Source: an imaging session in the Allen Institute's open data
# Inhibitory cells in the visual cortex of a mouse that ran instead of playing

This mouse was supposed to lick for water whenever a flashing picture changed. It was offered 346 such changes and scored on none. Instead it ran, covering about 1.7 km in the hour. For ten minutes it braked at almost every change, and then it gave that up too.

The inhibitory neurons of its primary visual cortex carried on. They still marked the changes at the end of the hour, though more weakly, and many of them climbed steeply whenever a flash was left out. That climb looks like a signal of violated expectation, but a plainer reading fits it here. Most inhibitory cells near the cortical surface were most active when the mouse ran in front of an empty screen. Pictures held them down, and a missing picture let them go. I call them blank cells, and I call the cells that did the opposite picture cells.

## The circuit and the experiment

Cortical inhibitory neurons come in several families. From other work, parvalbumin cells inhibit the cell bodies of excitatory neurons and somatostatin cells inhibit their dendrites. VIP cells, common in the upper layers, mainly inhibit somatostatin cells and so can relieve excitatory neurons of inhibition. Layer 1, at the surface, has further types of its own. The balance among these families helps set where and when the cortex is open to input.

In this five-month-old male, the calcium indicator jGCaMP8s was expressed in inhibitory neurons regardless of family. A two-photon microscope followed 445 cell bodies about eleven times a second, at eight depths from 32 to 320 µm, roughly layer 1 to the top of layer 4. The families could not be told apart, so every family name attached to these cells below is a guess. Signal sizes are percentages of each cell's mean fluorescence during the hour of pictures, and are probably underestimates. Errors are standard errors.

One of eight natural pictures appeared for 0.25 s every 0.75 s, with grey in between. It repeated for typically 9 s before changing to another. On 217 occasions a flash was omitted. Five minutes of grey came before and after this hour, and ten showings of a 30 s film closed the session. By the protocol, these pictures were a second set, introduced after training and already seen in an earlier session. The cells began to respond within 0.1 s of each flash.

## The cells marked changes long after the mouse stopped braking

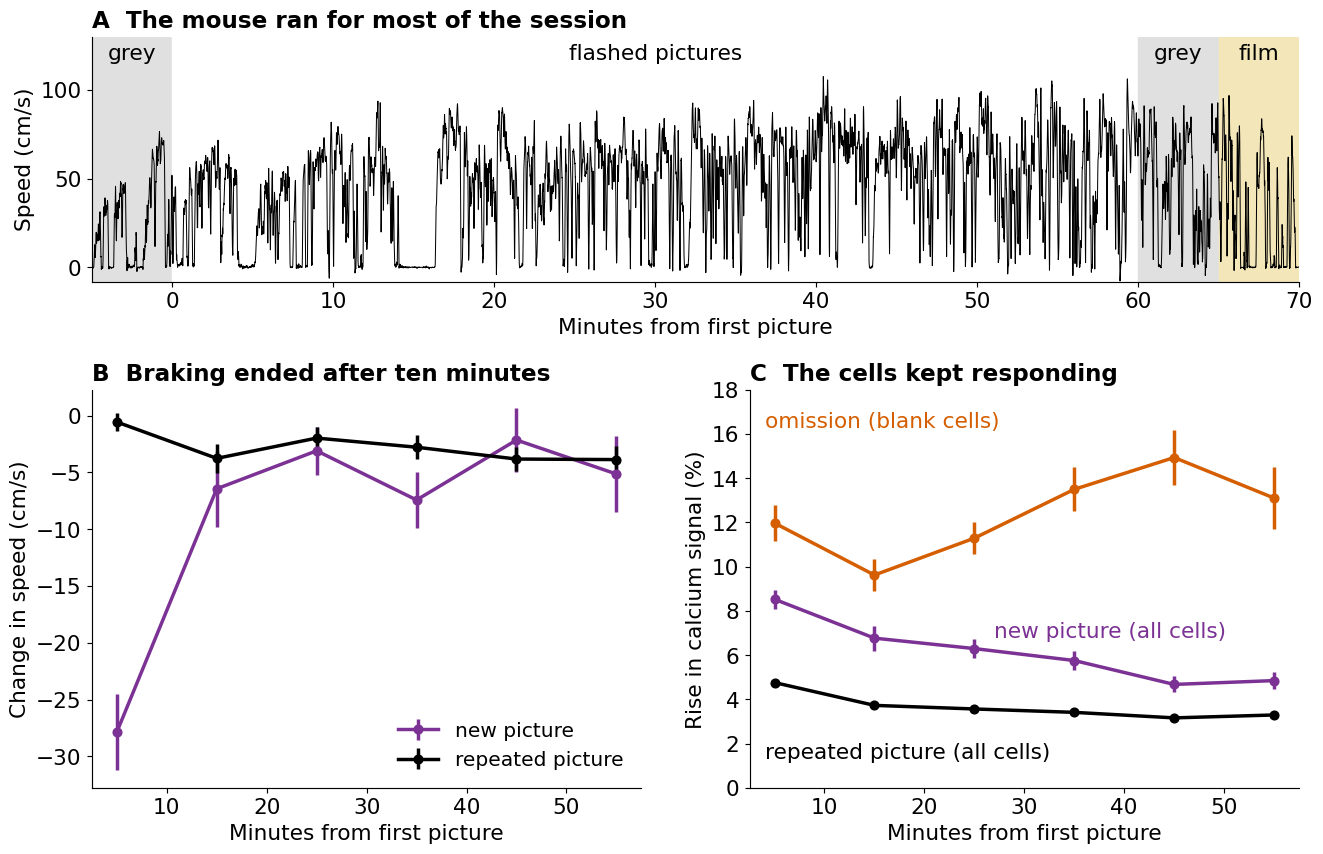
The mouse ran for 82% of the hour, at a median of 59 cm/s when moving (panel A). No lick was registered even for five free drops of water at the start. The 131 licks registered during the hour came in eight clusters, nearly all while the animal stood still. It may not have been thirsty, or the spout may have been badly placed.

It clearly saw the changes. In the first ten minutes it slowed at 39 of the 41 changes that found it running, by 28 ± 3 cm/s on average, against less than 1 cm/s after a repeated picture (panel B). Over the remaining fifty minutes the two were indistinguishable, at 5 and 3 cm/s. Trained mice usually stop in order to lick, so my guess is that this was a learned habit dying out for lack of reward. The mouse still reacted to the screen. Omissions in those fifty minutes slowed it by about 6 cm/s more than ordinary flashes did, and to the end its speed wobbled by about 2 cm/s in time with the flashes.

The cells' change signal weakened but survived (panel C, running periods only). A new picture raised the average cell's signal by 8.5% in the first ten minutes and 4.8% in the last twenty. That was 1.8 and then 1.5 times the response to a repeated picture, and the excess over a repeat more than halved. Even so, on held-out flashes the population ranked a change above a repeat 95% of the time in the first third of the hour and 97% in the last. The change signal therefore needed neither a reward nor a visible reaction on the day. It probably arises from adaptation in the visual pathway, which runs whether or not the animal uses the result.

## An empty screen drives inhibitory cells near the surface

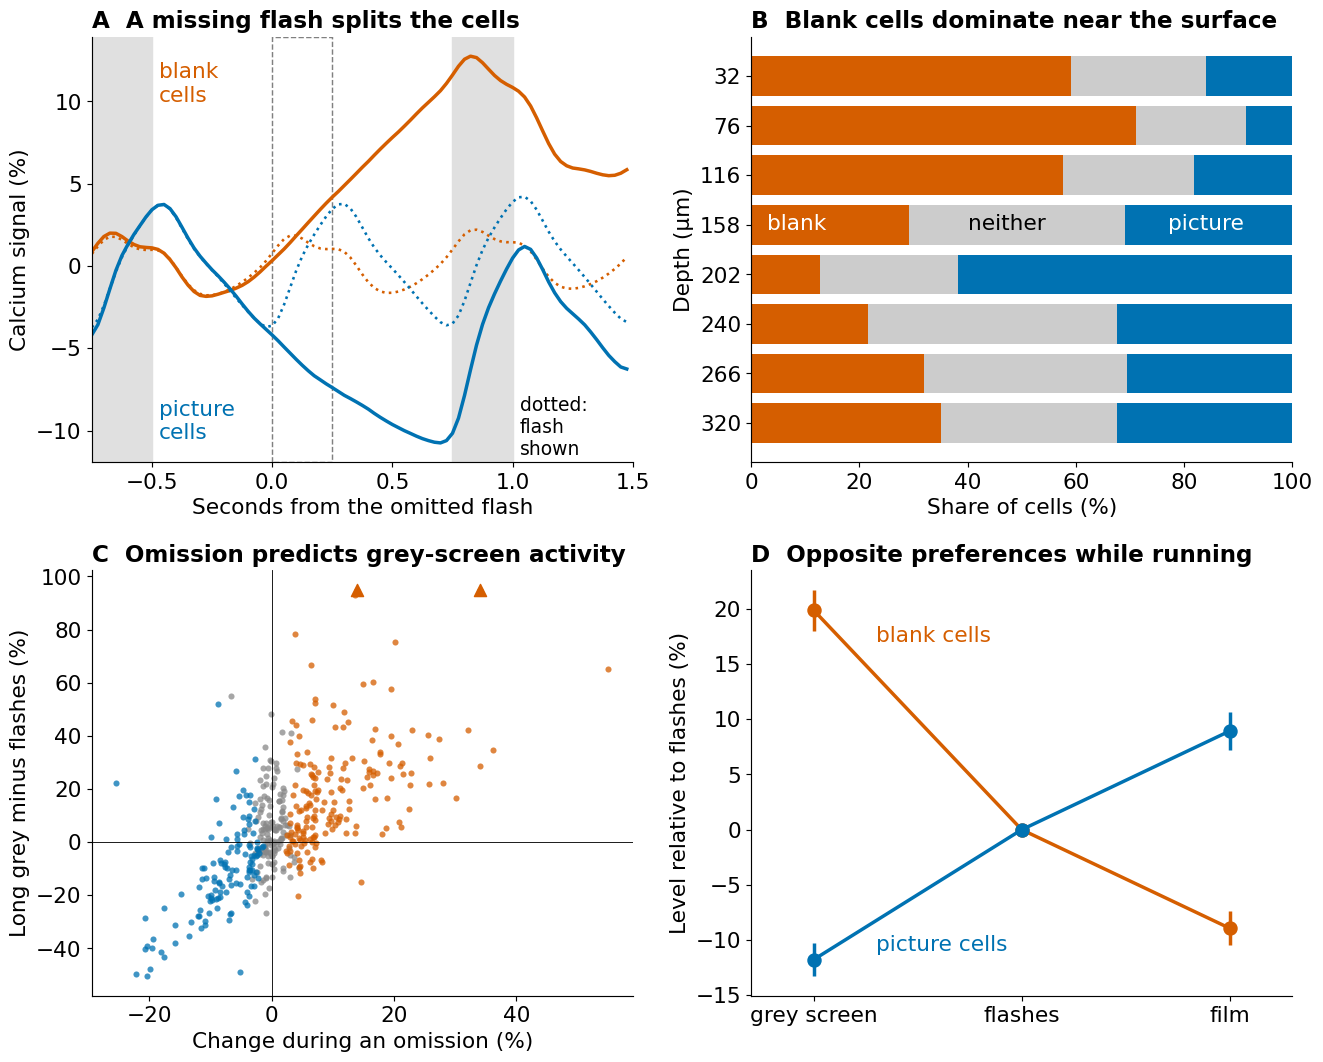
When a flash was omitted, 178 cells (40%) rose, by 11% on average within three quarters of a second. These are the blank cells. Another 125 (28%), the picture cells, fell by 8%, and the remaining 142 did neither reliably (panel A; shading marks flashes and the dashed box the missing one). The groups are the two ends of a continuum, but a cell's place on it was very stable. Responses in the first and second halves of the omissions correlated at 0.95 across cells. Light from the surrounding tissue did not create the pattern, which was nearly identical whether that light was left in or fully removed.

Depth mattered a great deal (panel B). From 32 to 116 µm, blank cells outnumbered picture cells by 106 to 24 and made up 63% of all cells. From 202 µm down they made up 25%. The trend was not steady. Their share peaked at 71% at 76 µm, fell to 13% at 202 µm, and recovered to a third in the two deepest planes, where they were as common as picture cells.

VIP cells are known to ramp up between familiar pictures and through omissions (Garrett and colleagues, eLife, 2020), and many blank cells are probably VIP cells. Picture cells probably include somatostatin and parvalbumin cells. However, 26 of the 44 cells in the shallowest plane were blank cells, at a depth where VIP cells should be a minority. The ramp probably extends to other types. One candidate is the Sncg family, which is suppressed by visual stimuli and active during running (Bugeon and colleagues, Nature, 2022).

## The omission ramp looks like a return to the grey-screen level

A cell that detects a missing event should respond after the event fails to occur. Blank cells did not wait. In 87% of them the climb began before the flash was due, typically 0.2 s before, which is 0.3 s after the previous picture vanished. Their signal was already rising at 12% per second around the due time, and it continued at 14 to 16% per second with no distinct burst. On ordinary cycles the same climb began. The arriving picture added a brief bump and then cut it short.

The long grey period suggests where the climb was heading. With the mouse running, blank cells settled 20% above their level during the flashes, and they were still 18% above it in the fifth minute, when no flash could reasonably be expected. Picture cells sat 12% below theirs. Across all cells, the response to one missing flash predicted the response to five minutes of grey, with a rank correlation of 0.66 (panel C; triangles are two cells off the scale). The same relation held, at 0.63, for the grey screen shown before the day's first picture.

The film, which never goes blank, pushed both groups the other way. Blank cells fell 9% below their level during the flashes and picture cells rose 9% above it (panel D). On average, grey screen, flashes and film thus line up like three doses of visual input, with one set of inhibitory cells giving way to another. A little over half the cells in each group followed that full order, and the film also differs from the flashes in content and motion.

The likeliest mechanism is a steady excitatory drive to blank cells, opposed by suppression that each picture recruits and that wears off in a few tenths of a second. This fits the known suppression of VIP cells by high contrast, and their mutual inhibition with somatostatin cells (Millman and colleagues, eLife, 2020). It also agrees with spike recordings in which visual cortical neurons ramp straight through omissions (Nitzan and Buzsáki, Science Advances, 2025).

Two cautions apply. The flash rhythm never varied, so a learned timing signal could be hidden within the ramp. And the two groups did not behave as a simple seesaw. On omissions when blank cells rose more in the running mouse, picture cells fell less (correlation 0.45), so shared fluctuations outweighed any sign of one group inhibiting the other.

## A change of picture echoes for seconds

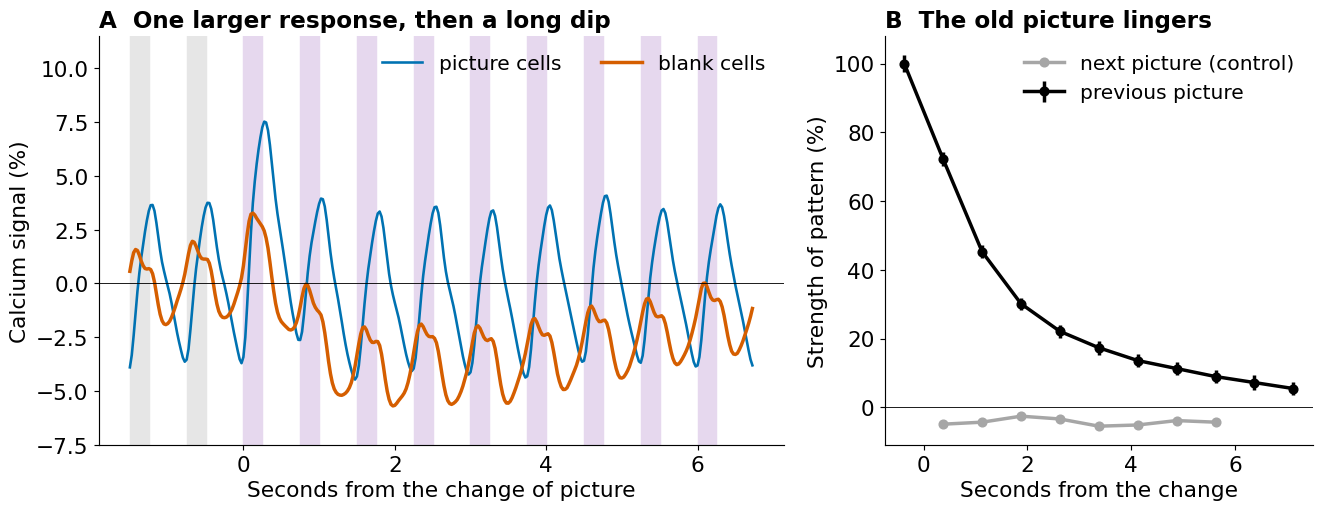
A new picture raised the average cell by 5.7%, against 3.4% for the same picture once it had been repeating. In all, 209 cells (47%) responded more to the change and only 13 responded less. This adaptation took a single step: by the second showing, 0.75 s later, the extra response had gone (panel A; purple marks the new picture).

Blank cells then did something much slower. Between 1.5 and 3 s after the change they sank 3.6 ± 0.5% below their earlier level, about a third the size of their omission ramp, and they took six to seven seconds to recover. The dip was reliable in 102 of the 178 blank cells, and none went the other way. Picture cells as a group barely moved (0.3%).

Braking does not explain the dip. It was 4.1% after the first twenty minutes, when the mouse no longer braked for changes, and 4.4% on the 34 changes through which speed held steady. Speeding up could mask it, but against repeats with a similar change of speed it measured 3 to 5% whether the mouse slowed or accelerated.

My guess is that a new picture recruits slow inhibition onto blank cells, for instance through GABA-B receptors. Against a direct local cause, the size of the picture cells' burst did not predict the depth of the dip on single trials (correlation 0.03). The recovery could also be a build-up toward the next change, since changes were never less than 7.5 s apart. Either way, the blank cells' average level carries a rough record of how recently the scene changed.

The identity of the old picture lingered as well (panel B). The pattern it had left across the cells was at 45% of its strength about a second after it was replaced, 22% after 2.6 s and 11% after 5 s. Yet the old picture did not blunt the next response. A cell that it had driven strongly responded no less to the new one, once the decay of the earlier signal is allowed for. So adaptation seems to belong to the inputs carrying a particular picture, and does not look like fatigue of the inhibitory cell. The residue itself may be nothing more than calcium clearing slowly, and is not evidence of continued firing.

## Running sets the level and the hour reshapes it

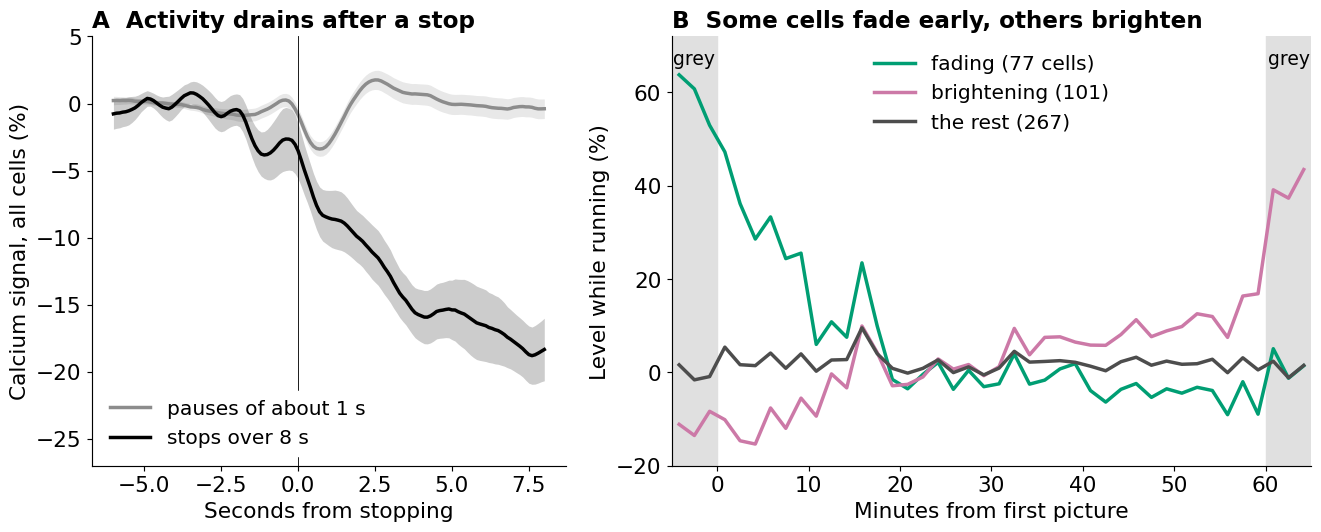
Running moved these cells more than the typical picture did. It raised the activity of 356 cells (80%) and lowered that of 27 (6%). The average cell was 20% brighter in sustained running than in sustained standing, about six times its response to a repeated flash. Blank cells gained 26% and picture cells 15%. A broad rise across inhibitory families during visual stimulation is known from other work (Pakan and colleagues, eLife, 2016).

Once this very fast mouse was under way, speed itself mattered little. Going from standstill to 20–35 cm/s added 17%, while going from there to more than 80 cm/s added only another 3%. The effect was also slow to leave (panel A). Pauses of about a second lowered the population by just 3%. During 13 long stops the signal reached half its fall in about 2 s and was down 19% after 8 s. Jolting of the brain would have ended with the last step and is an unlikely cause, but slow clearance of calcium probably stretches this decline.

Running also fed the omission ramp, which was 12.3 ± 0.4% in the running mouse and 5.6 ± 1.8% on the 17 omissions when it stood still. Flash responses grew with running too, about 1.6-fold. Acetylcholine is a plausible source of the steady drive that pictures interrupt. Cholinergic axons in visual cortex signal whether a mouse is moving in a nearly all-or-none way (Yogesh and Keller, eLife, 2024). Pupil size was not available here, so running cannot be separated from the arousal that comes with it.

Over the hour, picture responses and omission responses parted ways. From the first ten minutes to the last twenty, the running mouse's response to a repeated picture fell by a third, from 4.8 to 3.2%, with most of the loss coming early. Of the clearly driven cells, 86% declined. The decline held at matched running speeds, in the planes with the steadiest focus, and even in cells that were growing brighter overall. The omission ramp lost nothing, going from 12 to 14%. This is what one would expect if visual input habituates while the drive behind the ramp comes from elsewhere.

Beneath a fairly steady average, individual cells also changed their sustained level (panel B). Between the opening and closing grey screens, 77 cells (17%) faded by more than 25% and 101 (23%) brightened by as much. Much of this may be optical. The focus drifted by 1.5 to 6 µm, and both kinds of cell were commoner in the upper planes, which drifted most. The final jump of the brightening cells, about half their gain, is not drift: most of them were blank cells, answering the return of the grey screen.

Part of the fading may be real. Fading cells stood 32% above their mean in the first ten minutes of pictures and were down to 2% by about twenty minutes. Their boost from running shrank from about 52% of their resting signal to 35%, which uniform dimming would not produce, while that of stable cells slipped only from 25 to 20%. Even in the two steadiest planes, about one cell in nine faded. These cells may follow an early alertness that wore off, since their decline was under way before the first picture. That is a guess, because about 60% of the drift fell in the same period.

## Almost no cell was indifferent

Only one of the 445 cells showed no detectable response to flashes, changes, omissions or the film. The flash rhythm was present in 439, and 361 followed the film reliably from one showing to the next. Many of these effects were small: only 267 cells rose by more than 2% to an average repeated flash. Faint responses could partly be light from neighbouring fibres, and silent, dim cells would not have been found at all.

Nor was this inhibition an undifferentiated blanket. In all, 78% of cells distinguished among the eight pictures, including 95% of picture cells and 65% of blank cells. The population identified the picture on 99% of held-out repeated flashes. Probably each cell samples a slightly different set of excitatory inputs, and small biases add up across hundreds of cells.

In this one mouse, then, running raised inhibitory activity broadly, and the screen decided which cells carried it: mostly superficial cells when it was empty, and a deeper-lying set when it held a picture. Earlier training may have shaped that arrangement, but it worked for a full hour in which the animal earned nothing.

